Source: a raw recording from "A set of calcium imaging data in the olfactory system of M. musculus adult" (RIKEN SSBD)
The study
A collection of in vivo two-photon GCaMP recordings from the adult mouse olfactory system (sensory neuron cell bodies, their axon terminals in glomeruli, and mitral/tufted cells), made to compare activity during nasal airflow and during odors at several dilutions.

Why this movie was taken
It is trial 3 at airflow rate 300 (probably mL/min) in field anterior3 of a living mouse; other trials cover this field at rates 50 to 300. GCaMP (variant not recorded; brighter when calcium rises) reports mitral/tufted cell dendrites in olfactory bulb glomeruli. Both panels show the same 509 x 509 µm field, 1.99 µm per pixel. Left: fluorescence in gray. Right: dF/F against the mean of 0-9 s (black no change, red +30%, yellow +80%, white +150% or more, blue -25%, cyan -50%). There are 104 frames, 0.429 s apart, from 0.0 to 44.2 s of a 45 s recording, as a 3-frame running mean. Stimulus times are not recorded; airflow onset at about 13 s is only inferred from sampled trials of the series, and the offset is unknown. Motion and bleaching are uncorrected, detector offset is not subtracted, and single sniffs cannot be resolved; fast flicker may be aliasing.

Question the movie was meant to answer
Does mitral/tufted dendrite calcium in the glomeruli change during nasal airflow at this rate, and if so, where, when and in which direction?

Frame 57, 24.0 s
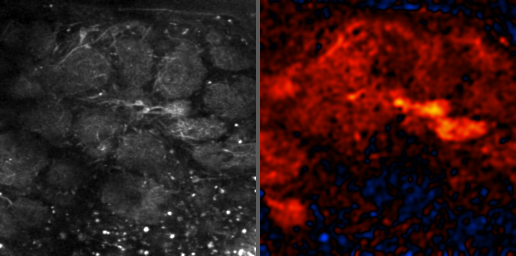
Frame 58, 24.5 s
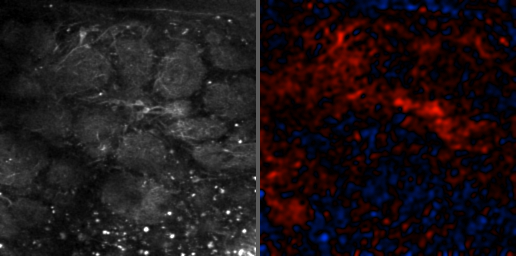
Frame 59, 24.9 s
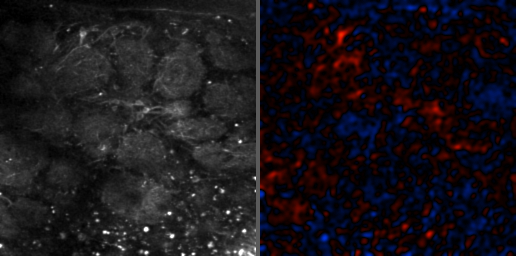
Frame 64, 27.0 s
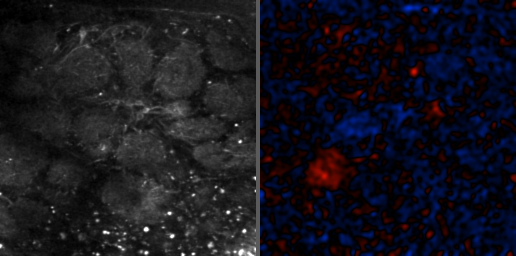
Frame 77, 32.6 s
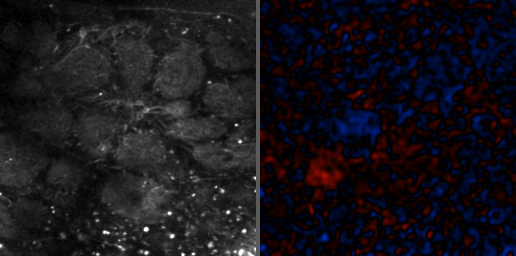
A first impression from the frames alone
One glomerulus gains calcium only as the main response ends and stays raised for about ten seconds. During the strong response this tuft is among the dimmest areas in its neighbourhood. As its neighbours clear, it fills in alone from about 25 s, reaches about 16% near 27.5 s, and stays raised until about 35 s (frames, with values from the notes). A rise after the shared drive has collapsed needs new calcium entry. The notes report similar late rises in all five other trials examined, including low rates. Possible causes are an off-driven receptor channel, rebound after inhibition by the strongly driven neighbours, or a slow input such as a trace odor that lingers or arrives late. A late rise at low rates, where the sustained excitation is small, would make simple release from strong neighbour inhibition less attractive (inference).

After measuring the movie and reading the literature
One smell-map unit brightens a second time, late
In all six recordings of this one patch of mouse olfactory bulb, the same small cluster of output-cell dendrites shows a modest second rise in calcium lasting about ten seconds, near or after the probable end of the airflow; its cause is untested.

First, what could not be tested: stimulus times are not recorded, airflow duration was never varied, and there is no trial without airflow. The cause of this event is therefore inference; the event itself is solid.

One glomerulus, about 81 µm across, joins the general onset response at about 13 s, declines, and then gains calcium a second time. In the main movie it dips to +5% at 24.5 s, averages +21% over 26-32 s, and is back to +1% by 36-44 s, while the ring around it stays at zero. The same rise is seen in 6 of 6 trials of this field, +13 to +20% with an outline drawn only from the other trials, and it exceeds all 2020 control patches in each trial. It fills the whole glomerulus evenly, and fine image structure in the late window matches baseline as well as it does at the end of the movie, which argues against drift or focus. Running averages and the dF/F display could not create it. The percentage depends on an unknown detector offset. All six trials are one field in one mouse.

Three measurements go against the first reader. The tuft has a clear onset response in 6 of 6. A second glomerulus rises late in the three trials tested at 200 and below, exceeding all controls over 32.6-37.3 s. And at rate 50 strongly driven pixels within 100 µm end at 16.3 s (median; latest 18.9), yet the target rises only at 24.0 s. Immediate release from strong neighbours is thus unlikely as the whole cause.

An off response to the end of airflow is my leading reading, at only about 45%. In 5 of 6 trials a driven glomerulus falls steeply at 23.6-24.0 s, suggesting flow ends then, and in 6 of 6 the second rise starts within 3.5 s of it. Against this, onset moves from 24.0 s at rate 50 to about 27 s at rate 300, and at the two low rates the trace begins to climb slightly before the inferred end. A slow recovery from inhibition or adaptation that lasts longer after stronger drive, or a slow response timed from onset, fits that trend. A trace odor or a breathing change also remains open, and receptor and circuit origins cannot be separated.

The nearest opened paper is PMC3578271: odor OFF responses in juxtaglomerular neurons, with duration varied. PMC4219419 reports occasional mitral off responses. What may be new is a repeatable late rise in a single glomerulus's output dendrites in airflow-only trials. The likely source paper could not be read, and its Fig. 1E may show it.

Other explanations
1. Slow recovery from inhibition or adaptation, or a slow late response timed from onset, lasting longer when drive is stronger (about 27%). For: graded onset, 24.0 to 27.0 s with rate; low-rate troughs before 23.5 s. Against: clusters near the inferred offset. Not separable here.
2. Simple immediate release from strongly driven neighbours as sole cause (about 6%). For: lag of 2-3 s after neighbours collapse at 300. Against: lag about 5-8 s at rate 50, with the target near baseline meanwhile (-1% at 18-22 s; trough -4%, within about 1 SD of baseline), so no clear suppression. Neuropil light could hide suppression at 200-300.
3. Trace odor, humidity or gas arriving late or building up when flow stops (about 14%). For: one glomerulus, slow rise and fall, a second glomerulus at lower rates. Against: nothing recorded shows it. Not excluded.
4. Breathing change at offset (about 5%). PMC3610170 says sniff bursts can give apparent offset responses. Breathing was not recorded. Against: most airflow-driven glomeruli stay at baseline at 200-300.
5. Motion, focus, bleaching or chance (about 3%): the tests in observation_details argue against these. Axial motion was only tested by proxy.
Receptor-channel and bulb-circuit origins cannot be separated for any of 1-4 or for the best reading.

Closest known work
Nearest: PMC3578271 (passages opened): juxtaglomerular neurons with OFF calcium responses to odor, shown by varying duration. Same: post-offset calcium rise in mouse bulb. Differs: odor, single interneurons, true offset test. Left as possibly new: a repeatable late rise in the output-cell dendrites of one glomerulus in airflow-only trials.
PMC4219419 (passages opened): mitral cells occasionally show odor off responses; none in almost 1000 external tufted cell-odor pairs. Differs: odor, cells.
PMC8059884 (passages opened): diverse glutamate drive to mitral/tufted dendrites, with slow rises and slow returns after odor offset. Differs: odor; no second rise in passages read.
PMC3610170 (passages opened): apparent odor-offset responses from sniff bursts in awake mice. Differs: odor, breathing-driven.
PMC13116878 (passages opened): cites airflow responses in about half of glomeruli in sensory axons and 80% in mitral dendrites. Differs: no late rise in passages read.
PMC6597857 (passages opened): clean-air responses in 9.5% of superficial tufted cells. Differs: no late glomerulus in passages read.
PMC8691435 (passages opened): air excites and inhibits specific bee glomeruli. Differs: insect; no late rise in passages read.
PMC3027679 (abstract opening only): flow rate shapes odor response in rat bulb.

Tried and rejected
Registration as cause (raw 0.211 vs registered 0.208). Random patches, baseline windows. Circular outline (leave-one-out). Edge shift and focus change by proxy. Three-frame averaging: it spreads signals by about 0.4 s and cannot make a ten-second rise, though it blurs onset times. The dF/F display cannot create it, as it is in the gray panel. A low baseline: the late window is also +10 to +20% above the end of each movie. Exact inversion of the color panel: color table not calibrated, only direction used. Rate-50 offset marker: none found. Rejected claims: sole late responder at 200 and below; tied to the end of neighbours' response at rate 50.

